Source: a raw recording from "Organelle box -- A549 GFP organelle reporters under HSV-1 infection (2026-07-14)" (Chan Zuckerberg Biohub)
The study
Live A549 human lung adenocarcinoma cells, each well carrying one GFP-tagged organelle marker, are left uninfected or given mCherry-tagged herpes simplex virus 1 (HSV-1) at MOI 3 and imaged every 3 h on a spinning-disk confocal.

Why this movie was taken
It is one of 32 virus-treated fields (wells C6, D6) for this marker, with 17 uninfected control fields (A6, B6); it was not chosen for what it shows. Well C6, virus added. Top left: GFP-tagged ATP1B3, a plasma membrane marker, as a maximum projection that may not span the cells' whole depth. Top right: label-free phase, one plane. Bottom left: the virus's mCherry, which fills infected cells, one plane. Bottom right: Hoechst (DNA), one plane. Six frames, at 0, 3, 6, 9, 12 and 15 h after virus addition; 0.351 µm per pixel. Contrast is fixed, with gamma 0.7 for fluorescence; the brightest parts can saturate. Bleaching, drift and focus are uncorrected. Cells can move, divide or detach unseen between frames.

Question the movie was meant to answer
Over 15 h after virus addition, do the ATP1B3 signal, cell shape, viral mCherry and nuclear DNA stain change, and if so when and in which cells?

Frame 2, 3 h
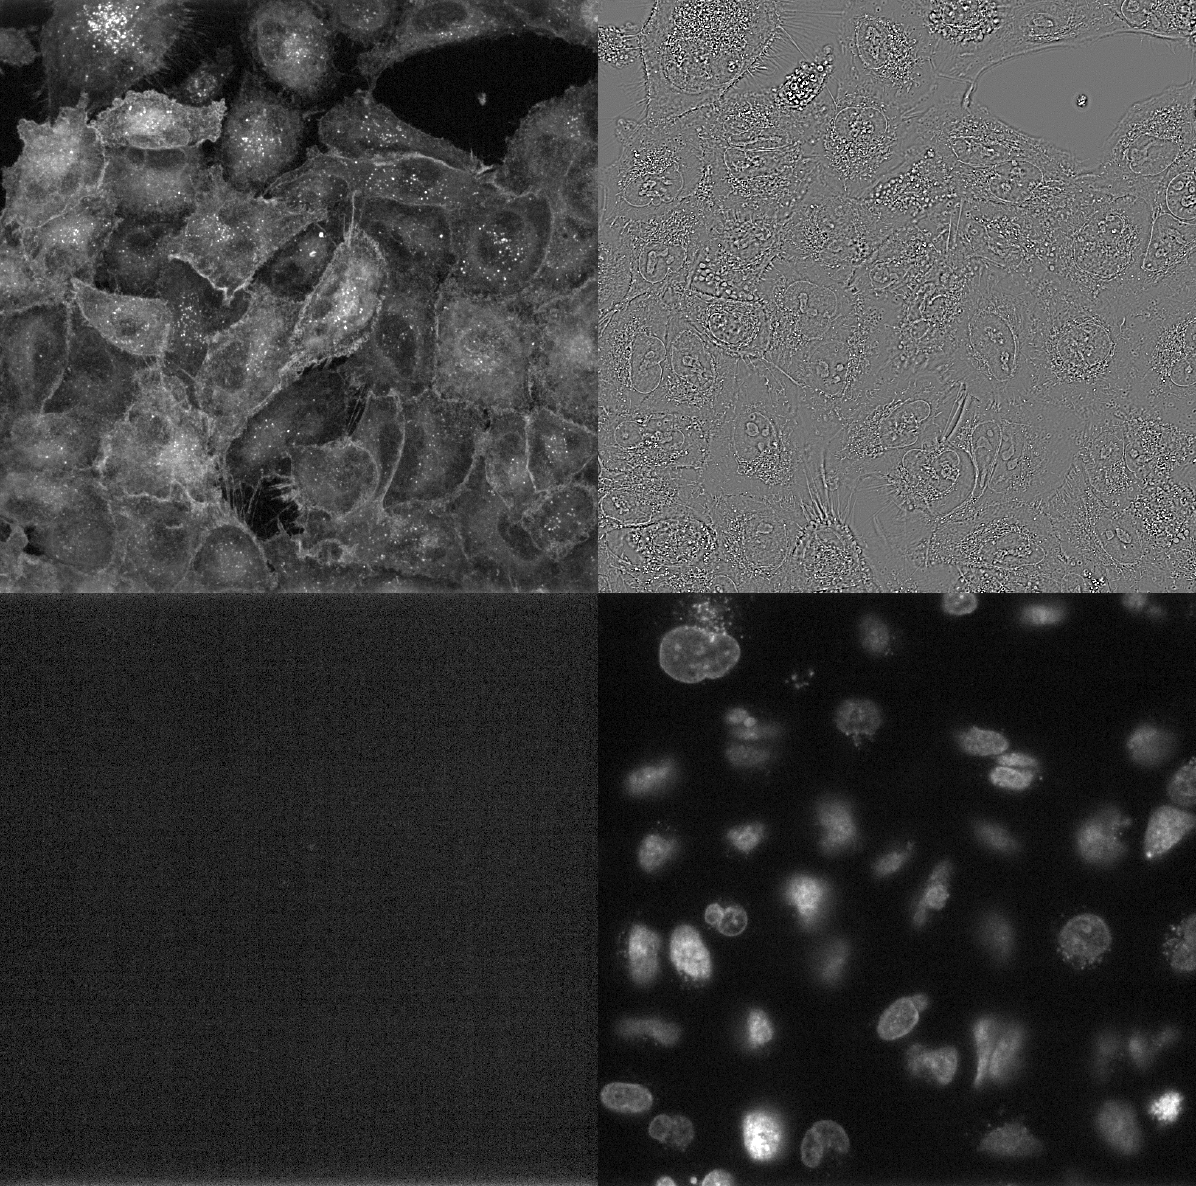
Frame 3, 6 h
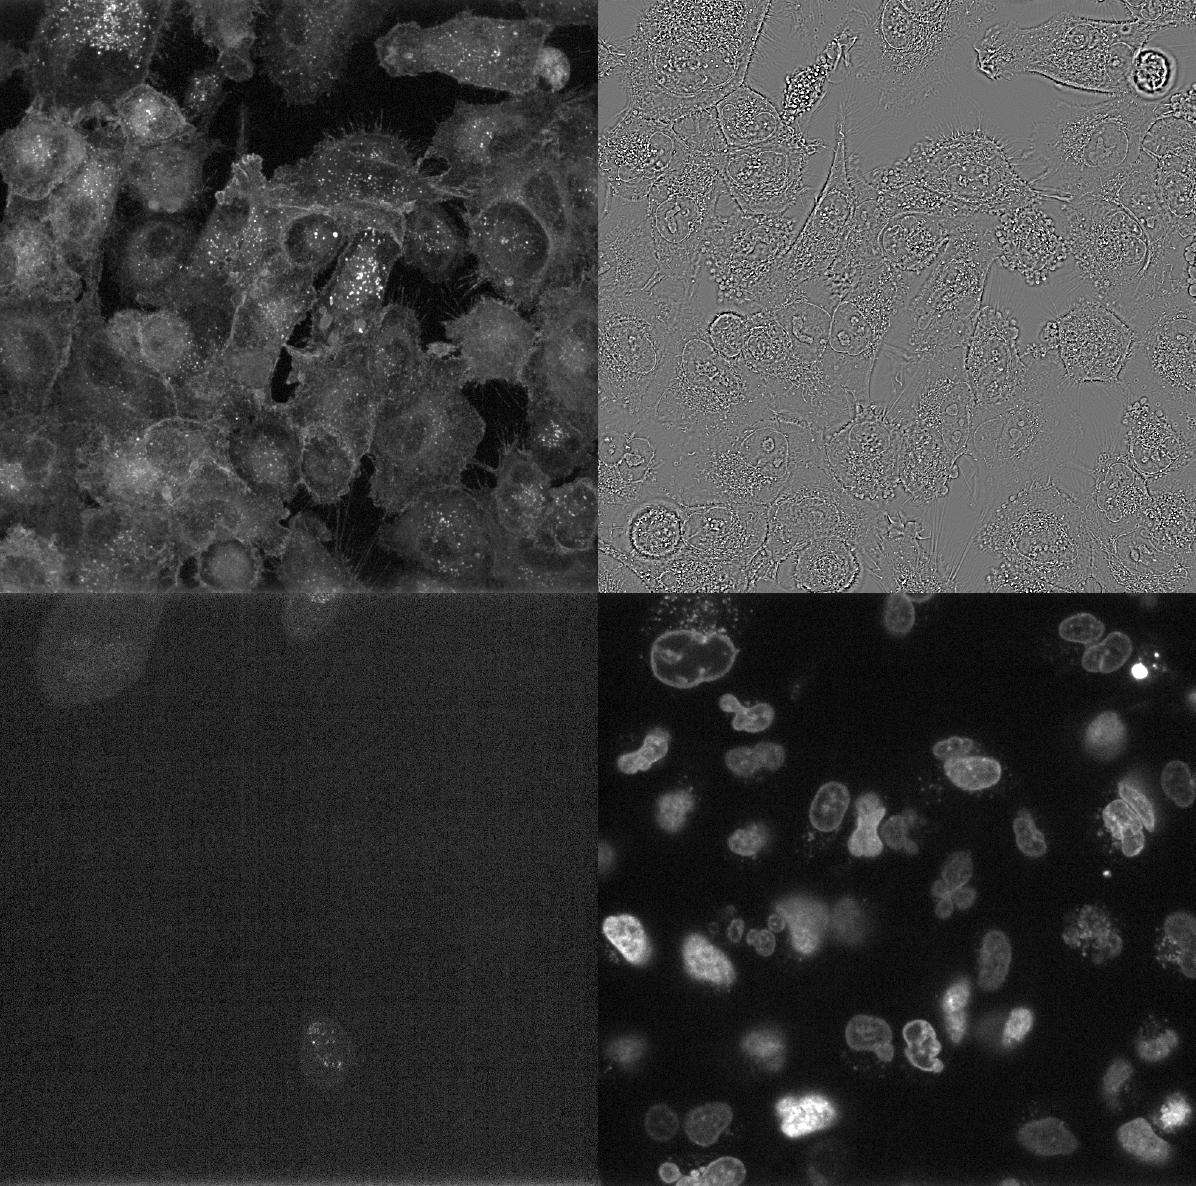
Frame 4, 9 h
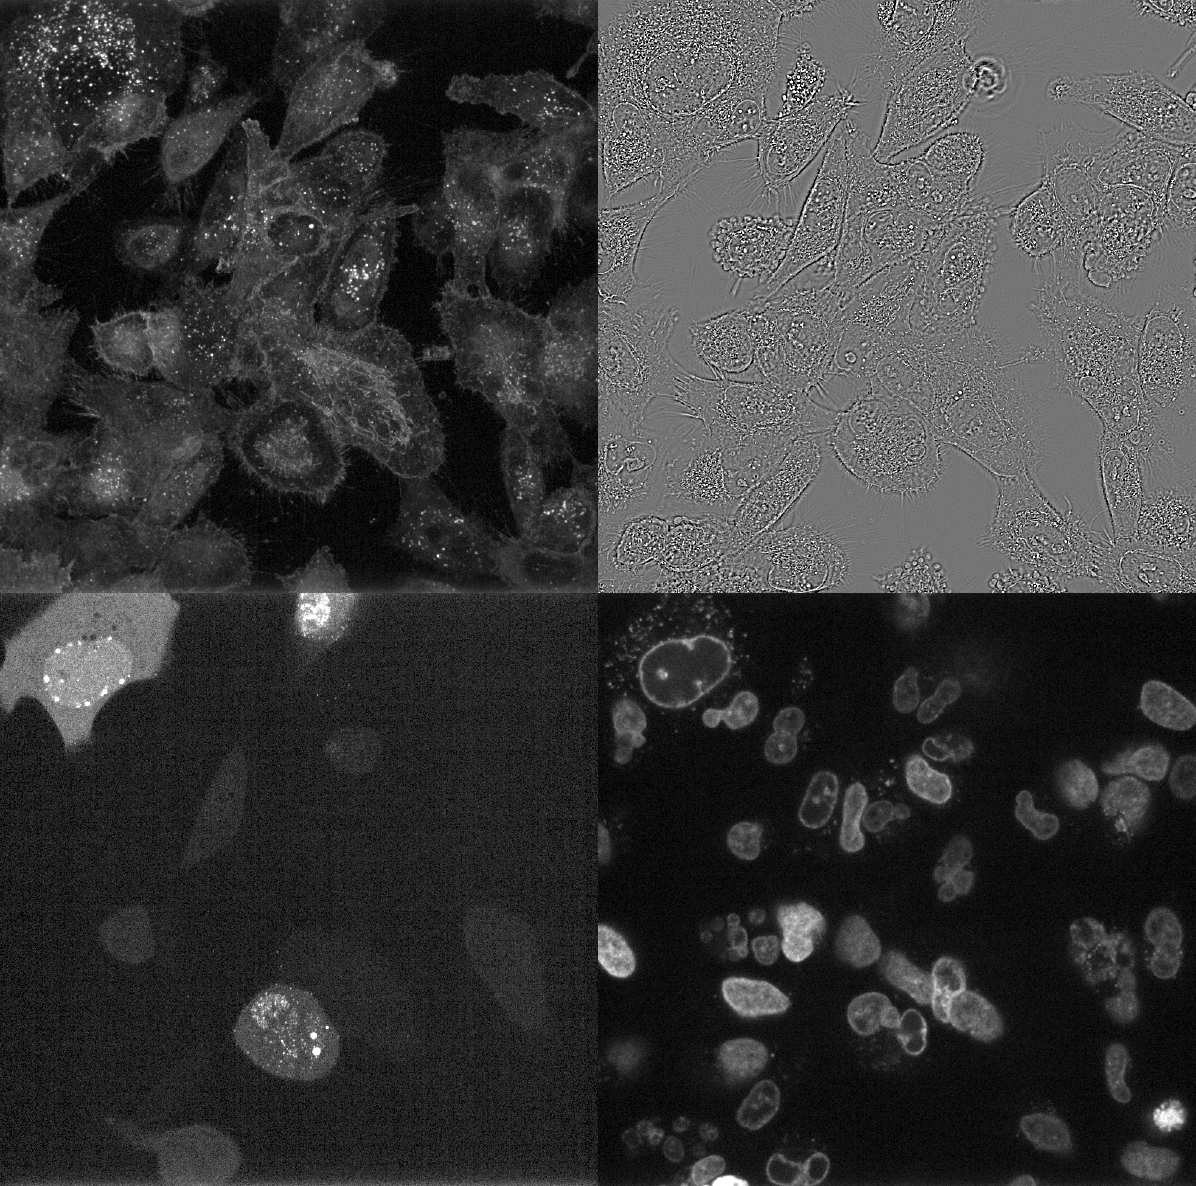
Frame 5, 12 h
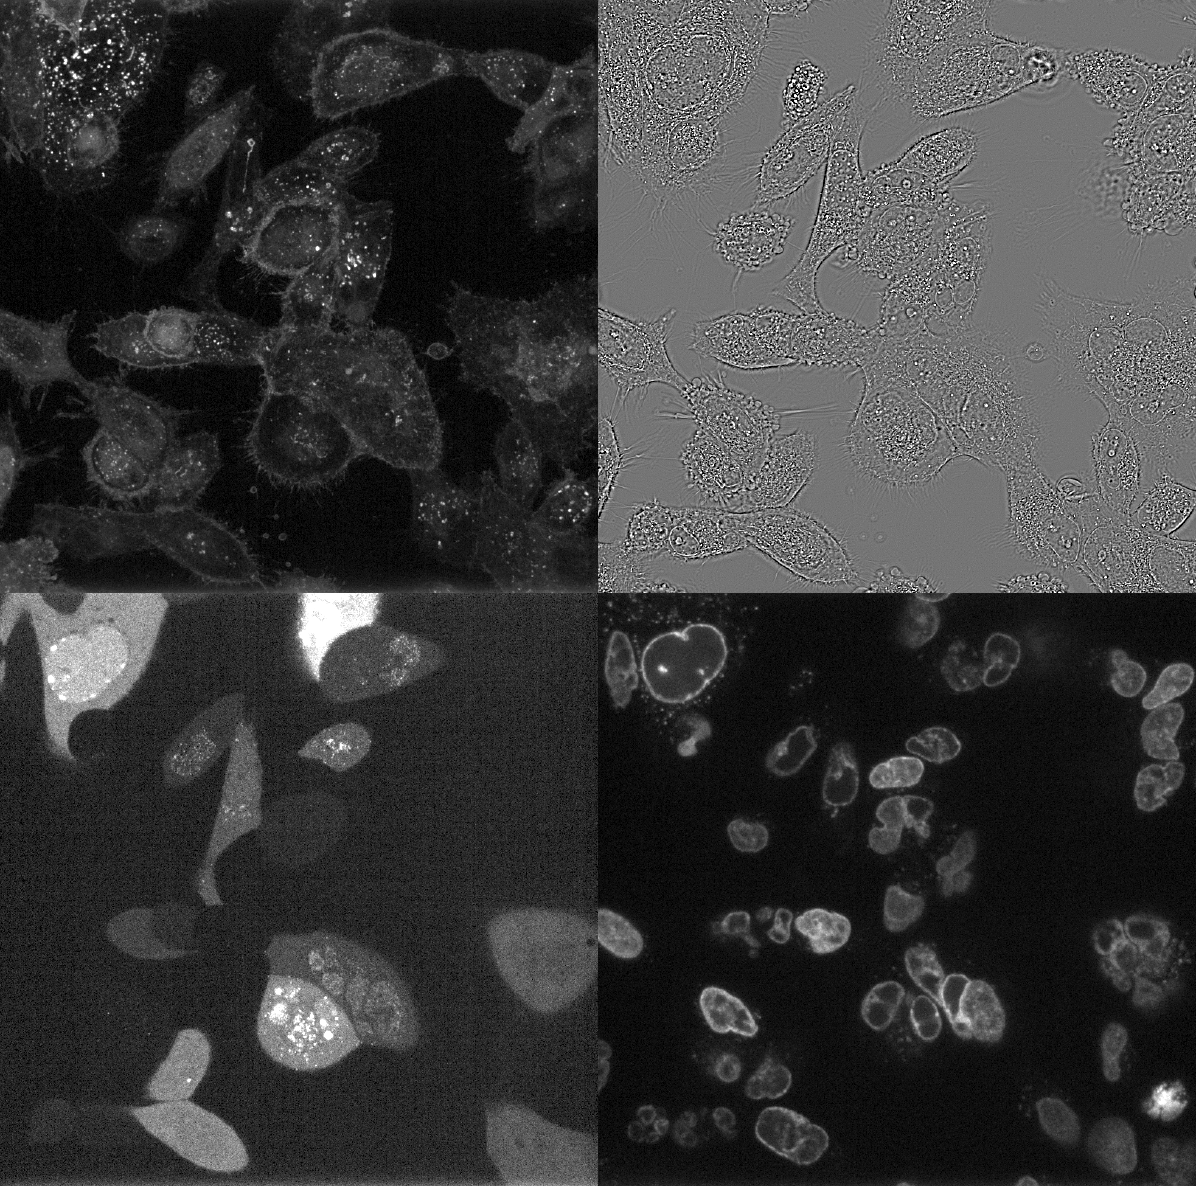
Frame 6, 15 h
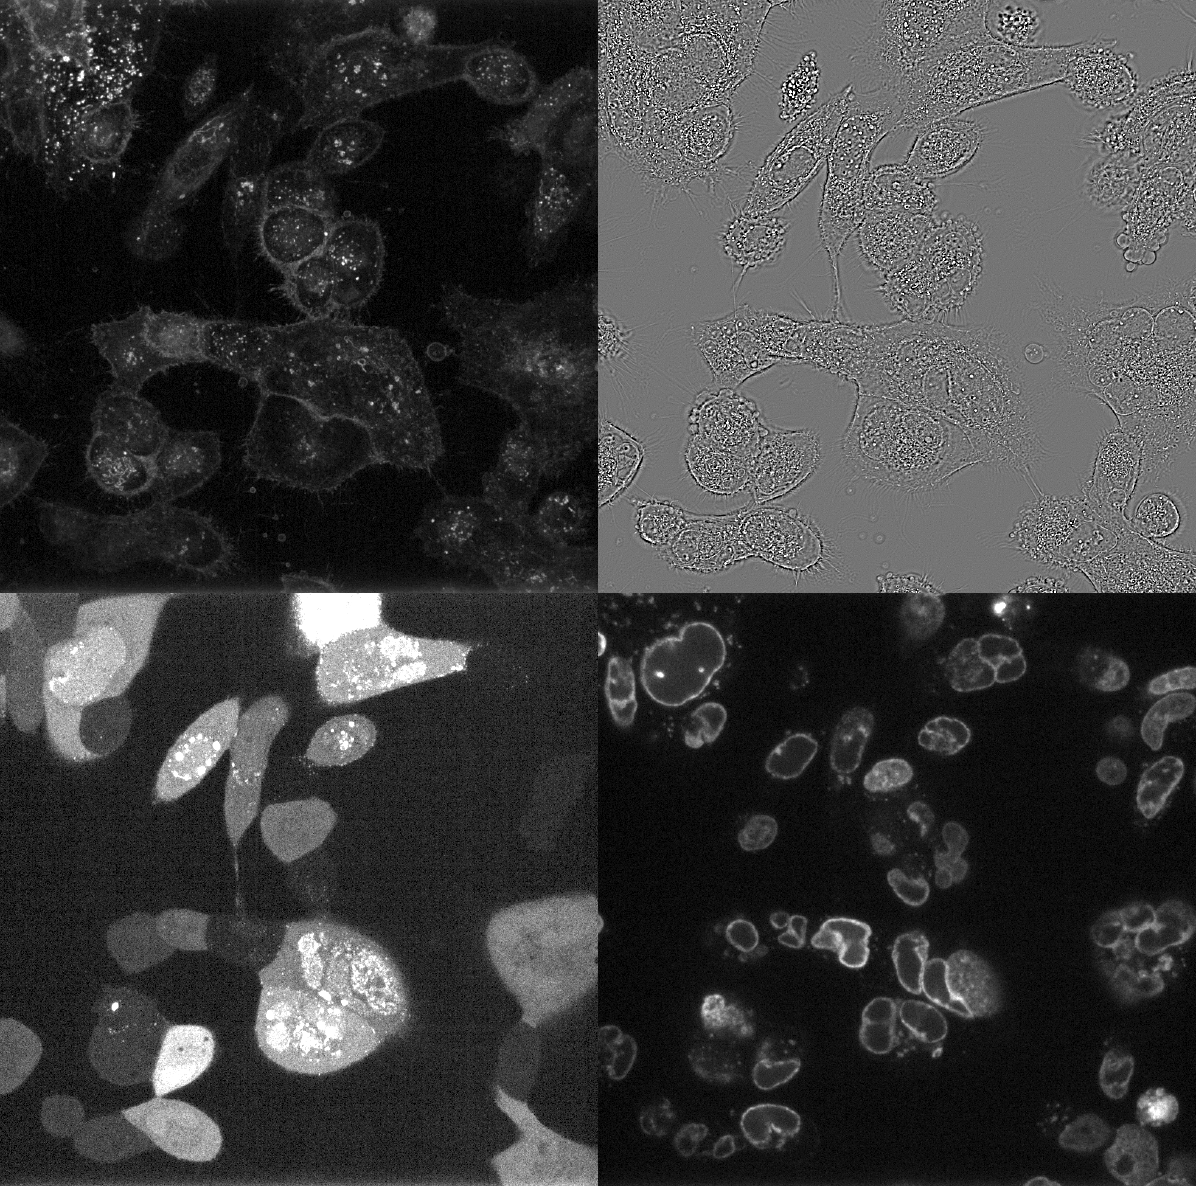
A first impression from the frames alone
Transient tubular ATP1B3 network appears as the cell becomes faintly reporter-positive, then breaks down to puncta. Seen: at 9 h this cell has a dense mesh of ATP1B3-positive strands around several nuclei. No such mesh is visible at 6 h, and by 12 h only scattered puncta remain while mCherry rises. My notes record similar tubules in another virus-added field at 9 and 12 h, and none in three control fields. Established: ATP1B3 must pass through the ER and Golgi to reach the surface, and herpesviruses remodel internal membranes. Inference: the mesh could be a brief secretory or endosomal tubulation stage early in infection, or surface folds trapped between merging cells. A plasma-membrane protein moving into tubules for only one sampled frame is not explained by gradual surface loss.

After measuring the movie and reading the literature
Surface pump seen in tubules in virus-treated cells
In all 4 herpes-treated fields examined, a sodium-pump subunit that normally marks the cell surface was seen in some cells as thin tangled strands around the nucleus, which looked like blobs or dots one frame (3 h) later at all 6 sites that had a later frame, while 2 uninfected fields showed none; what the strands are, and whether the virus causes them, was not tested.

First, what is missing. No organelle marker, surface label, depth stack, cell-tracked onset or stressed uninfected control exists here, and 43 of 49 fields were not examined. Organelle identity and viral cause are therefore inference.

ATP1B3 is a sodium-pump subunit that normally marks the cell surface. In the main movie it forms a mesh of thin strands around several nuclei at 9 h, not visible at 6 h and replaced by puncta and clumps by 12 h. Strand length in a fixed box was 143, 391, 78, 113 px from 6 to 15 h; a stricter threshold repeats the rise but not the fall. Viral mCherry there was just above background at 9 h and strong later.

Similar strands occur in all 3 other virus fields opened, from both wells, and in neither of 2 control fields. I followed 9 sites chosen because they had strands. None had clear strands one frame earlier, and 6 of 6 with a later frame then showed clumps, rings or puncta. Eight of 9 were mCherry-positive: by fixed box 3 turned positive in the strand frame and 5 earlier, but the boxes did not follow moving cells.

Shuffled scoring gave strands in 6 of 60 virus and 0 of 60 control patches (p = 0.027), but only 3 v 0 when definite (p = 0.24). I had seen the fields before, and patches are not independent. Within virus fields strands were in 5 of 39 mCherry-positive and 1 of 21 negative patches, too few to tie them to the reporter. The automatic detectors failed on the known example.

Could the processing have made this? A maximum projection can flatten surface folds into a mesh, its depth range may miss part of a cell, and DNA focus shifts between frames. That could alter when strands are seen. It explains less well why neighbours in the same frame lack them, or the curled strands inside spread cells. Sampling every 3 h means 'one frame' is not a duration.

I favour an endocytic or recycling tubule stage (about 50%). Secretory membranes (20%), surface folds (15%), non-specific stress (10%) and artefact (5%) remain.

No paper accompanies the data. The nearest paper opened, PMC8262985, shows transferrin-receptor tubules in HSV-1-infected cells depleted of CHMP4C. Left as new are the pump subunit as cargo and the live course. A 2012 paper on endocytic tubules in HSV envelopment could not be opened. Deciding tests: all 49 fields scored blind with tracked cells, 5-10 min z-stacks with endosome and Golgi markers, surface-only labelling, and a stressed uninfected control.

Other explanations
1. Secretory origin, with Golgi, TGN or ER holding newly made protein: about 20%. Curled perinuclear strands fit; no marker separates them.
2. Surface folds, ruffles, retraction fibres, or membrane trapped between fusing cells, flattened by the projection: about 15%. The main example spans several nuclei and touches another cell, so this is strongest there. Against: curled and ring-like strands inside well-spread cells, including a free-standing spindle cell, in other fields. Nuclei were not counted systematically.
3. Stress or retraction not specific to virus: about 10%. Controls stay confluent while virus wells thin out, and mCherry-negative examples exist.
4. Imaging artefact: about 5%. Hoechst focus changes between frames, and the GFP projection may not span the cell, so a shift in depth could make strands appear or vanish. Against: neighbouring cells in the same frame lack them, and they recur in both wells.

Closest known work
Nearest opened: PMC8262985 (Russell et al. 2021; passages). Same: recycling-endosome tubules in HSV-1-infected cells, and recycling membranes as an envelope source. Different: HeLa, fixed, transferrin receptor, tubules in about 25% of cells after CHMP4C depletion. Left as new: a sodium-pump subunit as the cargo, without that depletion, and a live 3-hourly course.
PMC11760598 (passages): cytomegalovirus expands Rab10-positive tubular membranes early; different virus and marker.
PMC11265375 (passages): HSV-1 gE retrieved from the plasma membrane in neuronal cells; viral cargo.
PMC7539533 (passages): HSV-1 surface remodelling by pUL56; no text hit for ATP1A, ATP1B or Na,K; tables unchecked.
PMC11360054 (search entry only): pump inhibitors and HSV-1 replication, not localisation.
PMC3492727 (Hollinshead et al. 2012, endocytic tubules used for envelopment; title): could not be opened, so it may already show part of this.

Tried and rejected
Two whole-field strand detectors and a first ridge count failed: they did not pick out the known 9 h mesh and did not separate virus from control. Not used as evidence either way.
Shuffled scoring of 120 nucleus-centred patches, frames 4-6, called before the key was read: strands 6 of 60 virus v 0 of 60 control (p = 0.027); definite only 3 v 0 (p = 0.24); strands or clumps 15 v 0. By field the 6 are D_6_13 3, D_6_6 2, C_6_9 1, C_6_2 0. Within virus patches: strands 5 of 39 mCherry-positive v 1 of 21 negative; clumps 9 of 39 v 0 of 21. I had already seen the fields, and patches share cells and fields, so p-values are only a guide.
Control fields are denser, with more diffuse signal, which may hide strands; I did not test this by adding a known mesh to a control.
Dropped from the first draft: that one mesh cell stayed mCherry-negative to 15 h; that reporter onset is tightly timed; that the signal was shown to move within one cell.

